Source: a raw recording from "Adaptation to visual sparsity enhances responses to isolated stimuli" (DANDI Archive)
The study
The authors image genetically targeted neurons of the motion-vision pathways in the optic lobe of living, head-fixed Drosophila by two-photon microscopy while the fly views light and dark patterns. They ask whether and how these neurons adapt to stimulus sparsity, that is, whether contrast changes are rare and isolated or dense.

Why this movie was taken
It is one recording of many, across cell types and flies, and was not chosen for what it shows. L5 lamina neurons (ON pathway) of a 2-7-day-old female express GCaMP6f (brighter = more calcium; w+; UAS-GC6f/R21A05AD; R31H09DBD/+). One optic-lobe plane, 930 nm excitation. Top: fluorescence. Bottom: change from each pixel's median in the clip (grey none, white brighter, black dimmer). First minute of 15 min: 195 frames, each averaging 4 raw frames, about 0.31 s apart at the stated 13 frames/s (the file also gives a conflicting 3). Background was subtracted and images smoothed; alignment jumps were undone in 3 raw frames; bleaching was not corrected. Speckle is photon noise, paired black and white edges may be motion, and faint stripes stray stimulus light. Stimulus identity and times, scale and orientation are not recorded; averaging hides fast changes.

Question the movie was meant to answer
Does calcium in L5 neurons change during visual stimulation, and if so where and when?

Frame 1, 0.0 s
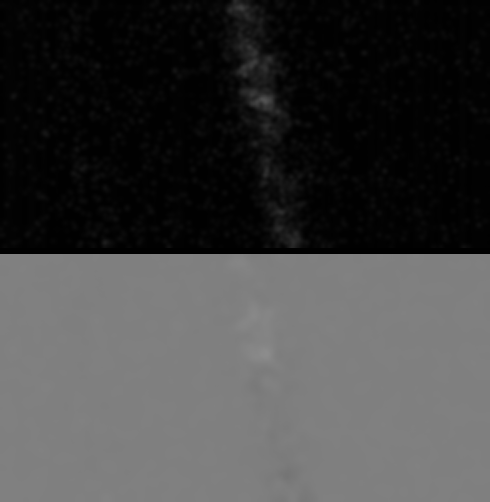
L5 neurons are lamina monopolar cells, one per visual column, whose axons carry signals into the medulla. In other work, photoreceptor input to L5 is mostly indirect: light hyperpolarizes L1, L1 releases less glutamate, and L5, relieved of inhibition, depolarizes and gains calcium, feeding ON-pathway cells such as Mi4 and Tm3. Its medulla arbors lie mainly in layers M1-M2 and M5, so terminals of neighbouring columns line up into bands across the retinotopic map. GCaMP6f reports calcium in them, and the experiment asks whether their signals adjust to how sparse contrast changes are.

Here one continuous, patchy band crosses the plane, probably L5 terminals in a single medulla layer, the patches being individual columnar arbors or varicosities. A barely detectable haze to one side may be a second layer, but I would not rely on it. Calcium is uneven: relative to their medians, arbors in one stretch of the band are slightly raised, brightest at one compact terminal, while those toward the opposite end are near or slightly below theirs. Neighbouring columns viewing different light levels could explain this, but so could slight tissue displacement or early, unbleached signal. With stimulus timing unknown, one frame cannot establish a response.

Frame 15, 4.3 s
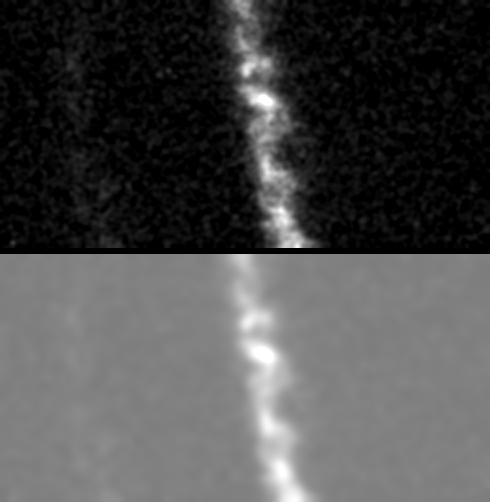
L5 terminals all along the band gain calcium together between 3.7 and 4.3 s, far exceeding an earlier, smaller rise near 0.6 s that was strongest in one stretch and had largely faded by 2.2 s. The band was dim just before the jump, with faint paired edges suggesting slight tissue displacement, but displacement cannot make the whole band brighten. Near-synchronous recruitment of many columns suggests a shared drive, probably a widespread light increment relieving L5 of L1's glutamatergic inhibition. Amplitude still differs between arbors, the compact terminal noted earlier being brightest, perhaps through local contrast or GCaMP6f level.

Background speckle also grows, so stray stimulus light or a change in laser power or detector gain may contribute. The gain is uneven along the band, which argues against simple scaling alone, and stray light would fit a brighter display. The faint parallel haze is now clearer, making a second L5 layer more plausible than I first allowed.

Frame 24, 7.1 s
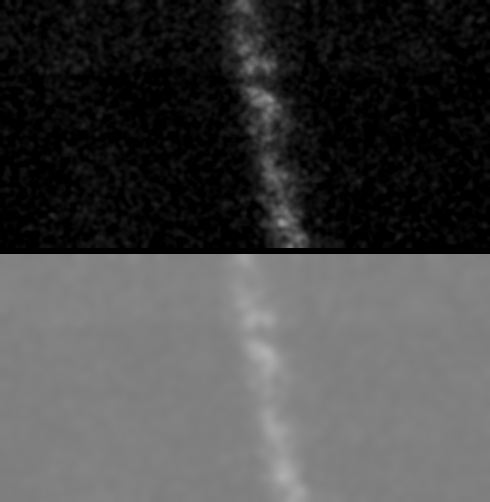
L5 terminals begin losing the calcium gained at 4.3 s while the display is apparently still bright. The band holds its peak at 4.6 s and has lost nearly half of the gain by 4.9 s, with background speckle undiminished. It falls close to its median by 5.8 s, then rises together again through 6.2 s to a second peak at 6.5 s that is at least as large as the first. By 6.8 s about two fifths of that gain is gone too, and by 7.1 s about two thirds. The whole band takes part each time, with the same compact terminal among the strongest, so the unevenness probably reflects lasting differences between arbors, such as GCaMP6f level, more than changing local contrast.

Background speckle nearly vanishes by 5.5 s and returns by 6.2 s. If it is stray display light, L5 follows successive bright episodes, as expected of an ON-pathway cell. At 4.9 and 6.8 s speckle still covers the field while the terminals dim, which weakens a pure gain artefact and hints at a transient response; at 7.1 s it is already uneven, so light may be ending. The undiminished second response gives no sign of adaptation. The parallel haze brightens faintly with each peak, supporting a second L5 layer.

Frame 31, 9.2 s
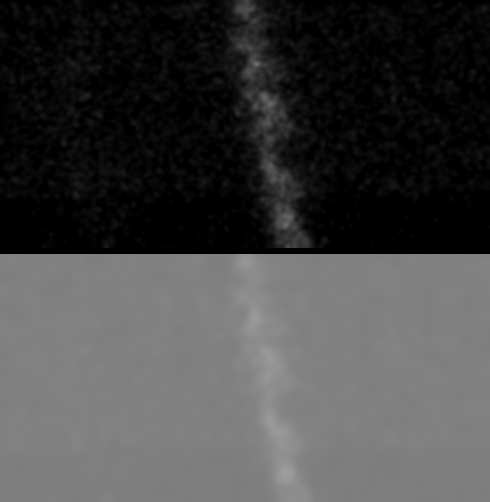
L5 terminals relax to about their median, or slightly below, by 8.0 s, then gain calcium again along the whole band. They are already strongly raised by 8.3 s and peak at 8.6 s, brightest in the same arbors, then lose about half of that gain by 8.9 s and more by 9.2 s. The parallel haze brightens weakly with them, further supporting a second L5 layer.

Background speckle now suggests the timing. At 8.0 s it fills only the later scan lines, while L5 is still low, and at 9.2 s it has thinned, most in the later lines, as if display light came on and went off mid-scan. L5 depolarization therefore probably follows a light increment. Its calcium falls by 8.9 s while speckle still fills the field, again suggesting a transient ON response rather than tracking of steady light. The response is about as large as the previous two, which argues against steadily deepening adaptation.

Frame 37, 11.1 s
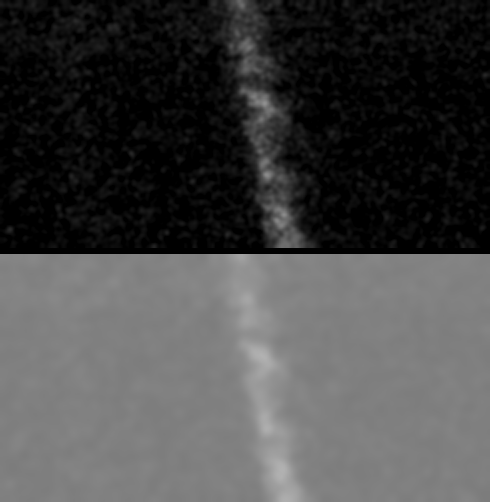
L5 terminals complete another rise and fall with the timing of a transient ON response. Calcium returns to about its median by 9.8 s, while background speckle is nearly absent. Speckle fills most of the field again at 10.2 s, when the arbors have gained only a little. They peak together at 10.5 s and lose about a third of the gain by 10.8 s, although speckle persists undiminished across the whole field. By 11.1 s two thirds is gone, but speckle has become uneven there, so light may already have ended within that frame. If speckle marks display light, L5 depolarizes after the increment and its calcium starts to decay while light stays on; a detector-gain change alone would not give that sequence.

The decline probably reflects high-pass signalling inherited from L1, with GCaMP6f slowing its apparent course, though local inhibition could contribute. The same stretches respond most, fitting stable differences between arbors. The parallel haze brightens weakly at the peak, again supporting a second L5 layer. This strong response shows no progressive weakening, but without stimulus sparsity it cannot test adaptation.

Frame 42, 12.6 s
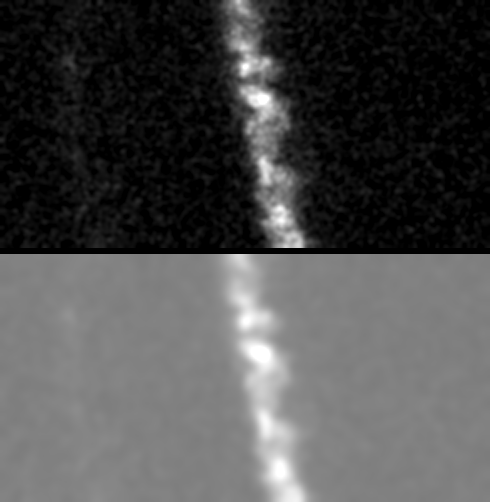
L5 terminals finish clearing calcium from the previous rise, reaching their median by 11.7 s and passing just below it at 12.0 s, then gain calcium together along the whole band at 12.3 s and further at 12.6 s. The slow fall and faster rise suggest a renewed drive after a recovery phase. At 12.0 s the band is still no dimmer than it was just before the first strong rise, so this is decay toward rest rather than an undershoot, and it gives no evidence that L1 adds extra inhibition in the dark.

Background speckle is low from 11.4 to 12.0 s and back by 12.3 s, again consistent with a light increment preceding the full response. Calcium has now peaked near 4.3-4.6, 6.5, 8.6, 10.5 and 12.6 s, every 2 s or so, so a repeating stimulus probably paces these columns, with light on for about half of each cycle. Faint stripes during the dim frames mean low speckle need not be complete darkness.

The parallel haze now forms a narrow strip with a weakly raised spot, strengthening the case for a second L5 layer. Responses remain strong; adaptation to sparsity stays untested.

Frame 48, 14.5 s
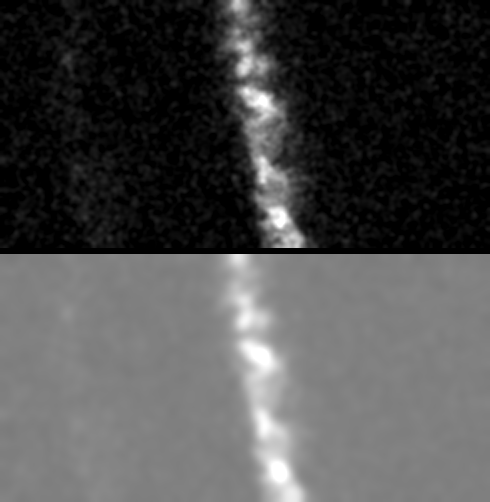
L5 terminals complete another cycle: calcium falls along the whole band from 12.6 s to about its median by 13.8 s, then surges between 14.2 and 14.5 s. About half the gain is gone by 12.9 s, while background speckle still fills the field, again favouring a transient ON response. Speckle weakens at 13.2 s, lasting longest in the earlier scan lines, and L5 simply keeps falling. If this marks light-off, no separate OFF rise follows, as expected if L1 then depolarizes and restores inhibition.

Speckle returns at 14.2 s, strongest in later lines, while L5 has barely risen; the slight gain there could be stray light or the earliest response. Because each frame averages four scans, such a boundary dates light onset only loosely, more so than I implied at 9.2 s. The roughly 2 s rhythm persists, the same compact arbors respond strongly, and the response is not visibly weakening.

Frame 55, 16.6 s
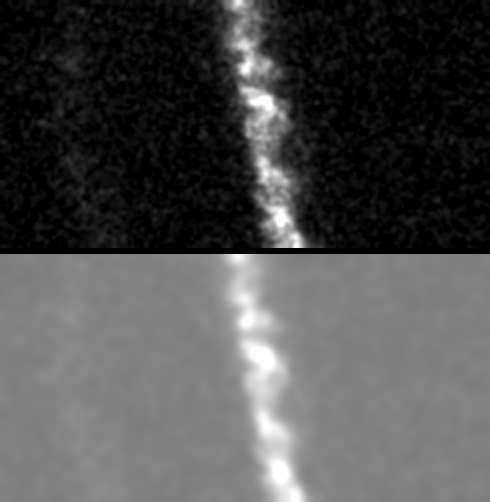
L5 terminals run through one more transient and begin the next, with calcium falling along the whole band from 14.5 s to its median by 16.0 s, then climbing again by 16.3 s and strongly by 16.6 s. More than half of the gain is gone by 15.1 s while background speckle still fills the field at full strength, so L5 again appears to signal the increment more than sustained light.

By 15.4 s speckle has nearly vanished, yet the arbors remain at about twice their median. Fluorescence that outlasts the speckle is hard to explain as additive stray light, and probably reflects residual calcium plus slow GCaMP6f decay. The fall continues at much the same pace before and after the speckle disappears, as if calcium entry had largely stopped before light-off. Speckle is back across the field at 16.3 s with the band only partly raised, consistent with light preceding the full response, though averaging blurs the latency.

The roughly 2 s rhythm holds, and the same arbors respond most. The response is about as large as the previous one, so no progressive weakening is evident.

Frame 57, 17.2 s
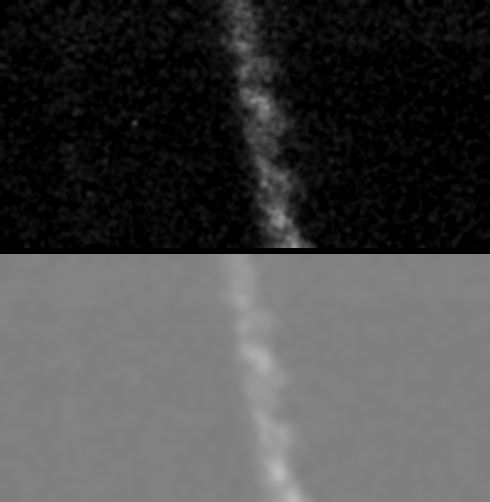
L5 terminals are already clearing the calcium they gained by 16.6 s, so that frame was at or near the peak of this transient. Calcium falls along the whole band, losing about two fifths of its rise by 16.9 s and about 70% by 17.2 s, though the arbors remain about three times their median. In other work, GCaMP6f signals take a few tenths of a second to halve, so this fall is about as fast as the indicator would allow. Calcium entry therefore probably dropped sharply soon after the peak, with extrusion and buffering clearing the rest.

Background speckle covers the field fully at 16.9 s but has become uneven by 17.2 s, so light may have ended within that last frame. If speckle marks display light, the decay again begins before light-off, consistent with a transient ON response. The brightest arbors at the peak remain brightest as all fade together, so no stretch shows a clearly sustained response. The parallel haze also weakens, fitting a second L5 layer sharing this drive.

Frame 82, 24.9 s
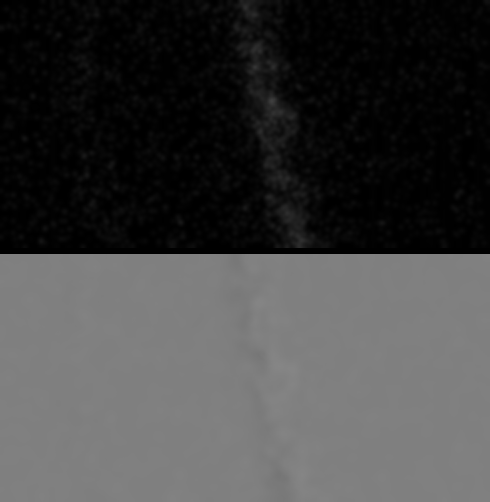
L5 terminals have stopped their repeating calcium transients and settled into a quiet state. Calcium falls below its median along the whole band by 18.5 s and stays at a steady, low level through 24.0 s. At the earlier 2 s rhythm, peaks would be due near 18.6, 20.6 and 22.6 s, yet the band shows no rise at or between those times. That level is as low as any seen before the first strong rise, so it is probably the resting state.

Background speckle stays minimal too, so the drive probably ended through a stimulus pause or sparser epoch, rather than L5 adapting to continuing flashes. The joint loss weakens an intrinsic oscillator as the source, but cannot by itself exclude a gain change. If the display is dark, tonic glutamate from L1 probably holds L5 inhibited; no OFF rebound is evident.

From 24.3 s calcium begins to creep up along the whole band, reaching about one and a half times rest by 24.9 s, while speckle rises slightly. Paired dark and bright edges show a sideways shift at 24.9 s, but a shift cannot add brightness summed across the band, so this is probably weak drive from a slightly brighter display.

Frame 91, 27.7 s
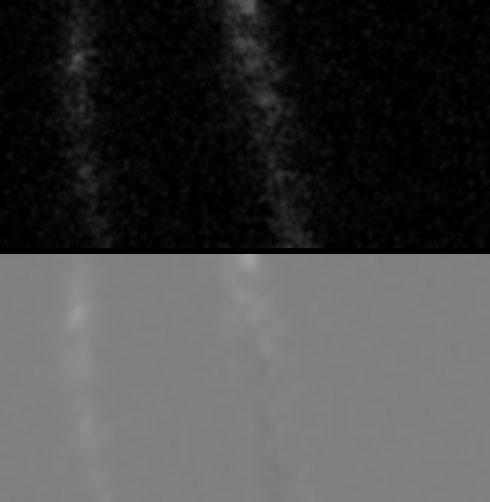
L5 terminals hold a weak, band-wide calcium rise: by 25.2-26.2 s the main band is at nearly twice its resting level, and it stays raised, with a slight dip near 26.5-26.8 s, through 27.4 s. Background speckle is modestly raised over the same seconds, so a slightly brighter display probably drives it; sideways shifts appear too, but they cannot raise the summed signal of the band.

A second, parallel L5 band then stands out sharply. It brightens first toward one end at 27.4 s and along its whole length by 27.7 s, with its own compact spots, still strongest at that end. This is the best evidence yet that L5 arborizes in two medulla layers here, probably M1-M2 and M5, though orientation is unknown.

This is probably a calcium response. It starts in order along the band, and at 27.7 s the same end of the main band is beginning to rise, to three or four times rest, while the other end is not. That end of the second band reaches about twice its rise in the earlier band-wide responses, so these columns may be driven better by this stimulus. A movement in depth that brings other terminals into focus cannot be excluded from these frames alone.

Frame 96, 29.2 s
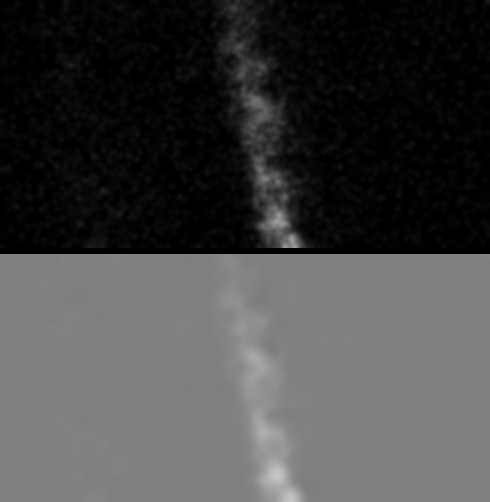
L5 terminals now gain calcium in sequence along the main band instead of all together. At 28.0 s arbors in the stretch nearest one end are bright while the opposite end is still near median. By 28.3 s the middle has joined, and by 28.6 s the far end is strong while the first arbors fade. By 29.2 s most of the gain is gone, with the last-recruited arbors brightest. Neighbouring columns view neighbouring points, so a bright edge or bar probably swept across the eye in about 0.6 s. Background speckle is raised only to about half the level of the earlier flashes, which could fit a small stimulus. Scan order cannot easily explain so slow a spread; movement may contribute, but would not readily produce this ordered rise and decay.

The second band responds in the same direction and earlier: its first end was strong by 27.7 s and its far end peaks at 28.0 s, about half a second before the matching parts of the main band. That ordered advance makes a focus change an unlikely cause. Its lead may mean this plane cuts different columns in each layer.

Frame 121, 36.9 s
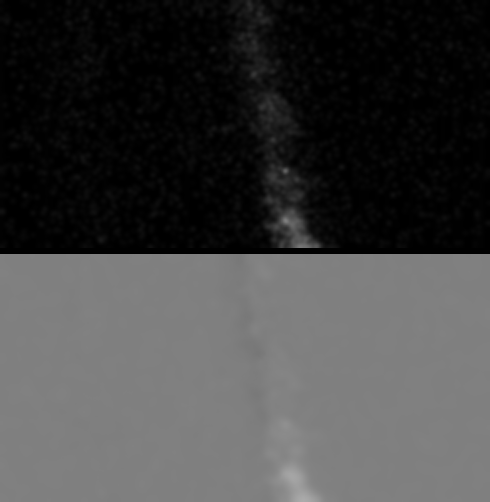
L5 terminals now respond locally, twice, at the same end of the main band. The arbors recruited last in the earlier sweep fade with their neighbours to a little above median by 29.8 s, then jump about threefold at 30.2 s while the rest of the band stays at or below median. They are still bright at 30.5 s and back to about median by 31.1 s. A fresh rise after such a decay means these columns received renewed drive, perhaps from a second bright feature, or another part of the same one, in their part of the visual field.

The whole band then rests from 31.7 to 35.7 s, with no event in between and background speckle low. After a faint beginning at 36.0 s the same end rises again, peaking at 36.6 s, grading into its neighbours, and is already weaker at 36.9 s. Paired edges show a sideways shift along the band at 36.9 s, but a shift cannot raise one end several-fold and leave the other at rest.

Locally patterned light fits better than the earlier full-field drive. Speckle is beginning to rise by 36.9 s, so more stimulus may be arriving.

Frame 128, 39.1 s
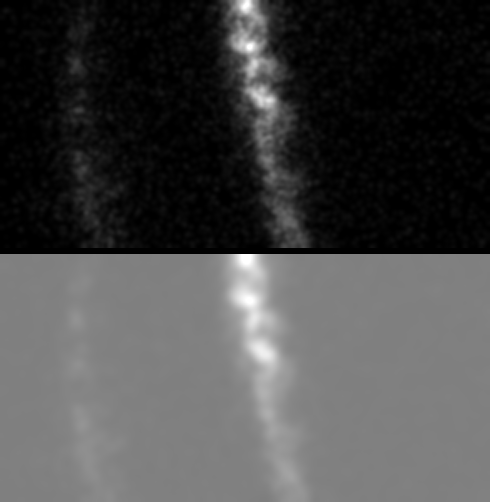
L5 terminals now pass calcium activity along the main band in the opposite direction to the 28-29 s sweep. After a slight rise at 37.5 s, strongest mid-band, the end recruited last in that sweep leads from 37.8 s and is strongest at 38.2 s. The middle has joined strongly by 38.5 s, and the opposite end by 38.8 s; at 39.1 s that end is brightest while the first arbors fade. Because the columns are retinotopic, a bright edge or bar probably crossed the eye the other way, in about 0.8 s. Background speckle rises to about half its level in the early flashes, peaking near 38.5 s, so the display probably brightens, but only in part.

The second band previously led but now lags by roughly half a second, appearing at its corresponding end by 38.8 s and along its length by 39.1 s. A fixed delay between layers would not reverse with direction, so this supports the plane sampling different columns in each layer.

The local 36.9 s rise had largely faded by 37.2 s, so it was a separate, brief calcium event in the end that now leads. L5 responding to both directions does not test direction selectivity.

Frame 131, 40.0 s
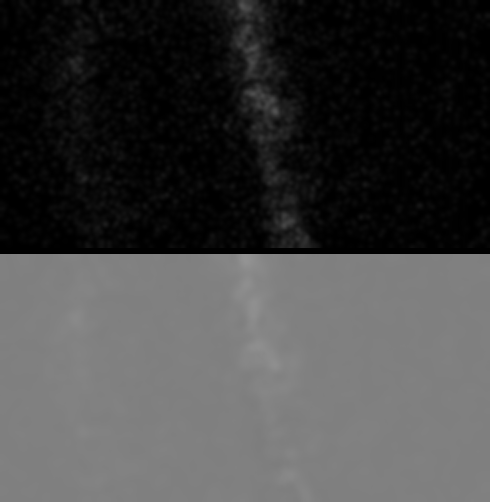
L5 terminals clear the calcium left by the second sweep, and the arbors recruited last are also the last to recover. Those at the end that peaked around 39.1 s lose roughly half their gain by 39.4 s and most of it by 40.0 s, when they sit at about twice their median. The end that led is already close to its median by 39.7 s. This ordered recovery is what a moving edge or bar would leave behind: each column's drive ends in turn, then calcium extrusion and GCaMP6f unbinding set the fade.

The last-recruited arbors decay smoothly here, without the renewed local rise that followed the first sweep at 30.2 s. A local event instead came before this sweep, near 36.6 s, and at the same end of the band. A pattern replayed in the reverse direction would probably give that arrangement.

In the second band, calcium stays raised longest at the end corresponding to the main band's last-recruited arbors, with a spot there at 39.4 s, then fades. Activity therefore progresses the same way in both layers, as expected if they share a retinotopic map. Background speckle remains modestly raised, but no new response has begun by 40.0 s.

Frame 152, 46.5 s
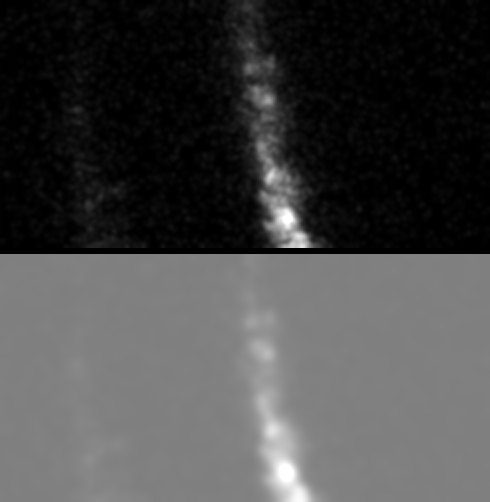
L5 terminals give one weak, brief rise at 40.6-40.9 s, strongest at the end that led the 38-39 s sweep, then rest from about 42.2 to 45.5 s at the low level of earlier quiet periods. There L1's tonic glutamate probably holds L5 inhibited. Background speckle, modestly raised until then, falls back over the same seconds.

Calcium returns abruptly and locally. At 45.8 s two compact neighbouring terminals between the middle and the end recruited last in that sweep are raised about fivefold while both ends are much less affected. By 46.2 s activity reaches the end that led the earlier sweep, and at 46.5 s that end is strongest by far, its own compact terminal brightest, with the opposite end only weakly raised. Speckle rises again only slightly, so a local or moving bright feature fits better than a full-field flash. The early mid-band spots show that the stimulus is not simply one edge entering from one end.

Whether a full sweep will follow is not yet clear. The second band is only faintly raised, mostly toward the same end. This strong response after several quiet seconds shows the terminals remain excitable, but without matched stimuli it cannot test sparsity adaptation.

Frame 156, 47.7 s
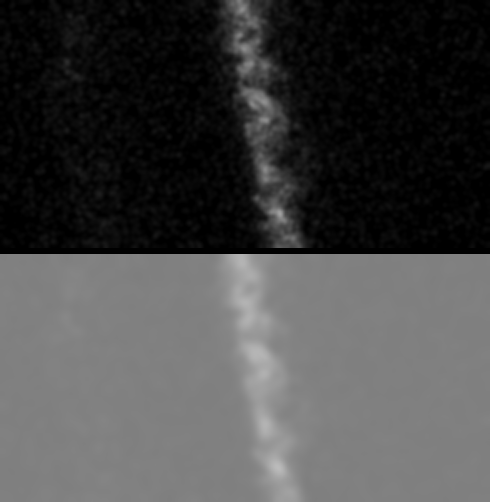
L5 terminals complete a third sweep of calcium along the main band, in the same direction as at 38-39 s. This settles the 46.5 s question: that frame caught a sweep starting, not finishing. The end already active then is joined by the middle at 46.8 s, while the opposite end is still far lower. By 47.1 s that far end is strong and the first arbors have lost much of their gain. A bright edge or bar probably crossed these columns again in about half a second, relieving L5 of L1's inhibition one column after another.

By 47.4 s the whole band is fading, but at 47.7 s it is still about four times its median. The leading end actually gains a little between these frames, and its compact terminal with it, while the rest falls. Background speckle is modestly raised and still climbing, so weak renewed drive from a brighter display is the likelier cause; a small shift could add to it.

The second band's activity moves toward the same end, in step with the main band this time. The direction is the same as in the lagging 38-39 s sweep, so a fixed delay between layers cannot explain both; a stimulus moving along a different axis of the visual field could.

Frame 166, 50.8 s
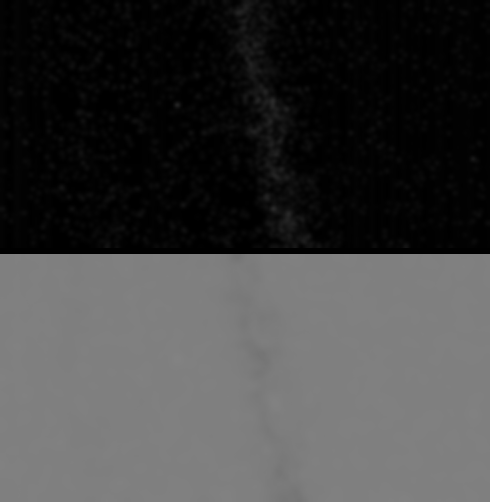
L5 terminals clear the calcium left by the third sweep and return to a low, resting-like state along the whole band. More than half of the gain present at 47.7 s is gone by 48.3 s, with a slower tail to about median by 49.2 s. That course fits excitatory drive ending, followed by calcium extrusion and GCaMP6f unbinding. The leading end, which had lingered at 47.7 s, falls with its neighbours, so any renewed drive there was brief. A slight excess remains longest toward the end recruited last, weakly echoing the sweep order.

Background speckle outlasts the response: it is highest near 48.0 s, about half its level in the early flashes, and fades only by about 50.8 s. If it marks display light, L5 again returns toward rest while the display is still brighter than in the quiet periods, as a transient ON cell would.

From 49.8 to 50.8 s the arbors lie slightly below median, at nearly the same level as in earlier quiet periods, so bleaching is slight and L1's tonic glutamate probably keeps L5 inhibited again. The second band also fades. No new rise or OFF rebound is evident.

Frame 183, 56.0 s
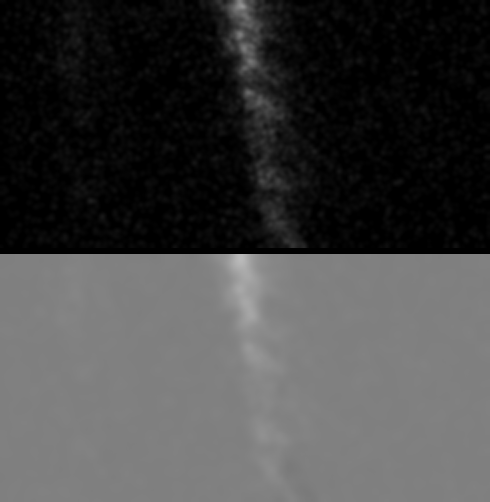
L5 terminals leave their resting state and enter a different mode: patchy, moderate calcium activity that lasts about three seconds. The band stays at rest through 52.6 s. By 53.5 s arbors in one half are raised, a compact terminal near mid-band most of all, while the other half stays near median. Activity spreads toward that half's end by 54.2 s and holds there through 54.8 s at three to four times rest. It then shifts back past the compact terminal, and by 55.7 s the middle and the opposite half are raised while the first end has faded to about median. At 56.0 s that first end jumps again, about fourfold in one frame.

GCaMP6f would have dimmed clearly over this time, so the columns probably received continuing, slowly shifting drive. A spatially patterned or slowly moving stimulus fits better than one fast sweep or a full-field flash. Background speckle climbs from 52.9 s to about half its early-flash level near 55.4 s, so the display probably brightens gradually. Small displacements, including a paired edge at 56.0 s, may exaggerate the changing pattern. The second band is only faintly raised until its matching end brightens at 56.0 s. The abrupt last rise may begin a new event.

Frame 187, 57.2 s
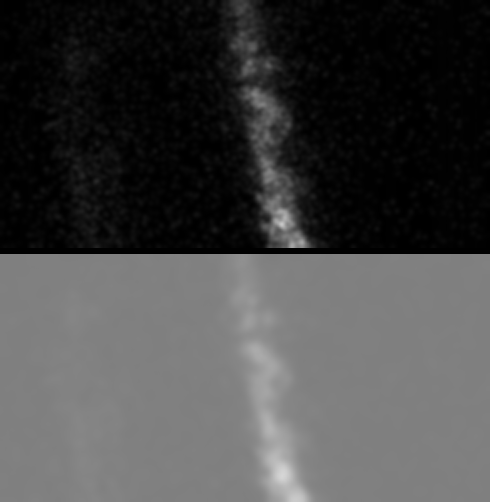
L5 terminals carry a fourth strong sweep of calcium along the main band, in the same direction as the first. The end already raised at 56.0 s leads, so that jump was its beginning, rising out of the slower patchy activity before it. By 56.3 s that end and the middle are strong while the opposite end is still near median. That far end joins by 56.6 s and is brightest at 56.9 s as the first arbors fade. A bright edge or bar probably crossed these columns in about half a second, relieving L5 of L1's inhibition in turn. Background speckle is only modestly raised and already falling, which argues against a full-field flash. The same arbors stay recognizable as the peak moves, so displacement cannot explain the order.

The second band brightens clearly, more than it did in the early band-wide responses, and shifts toward the late end in step with the main band, supporting a shared retinotopic map. By 57.2 s the first-recruited arbors have lost most of their gain, while the last-recruited ones still hold about half of theirs.

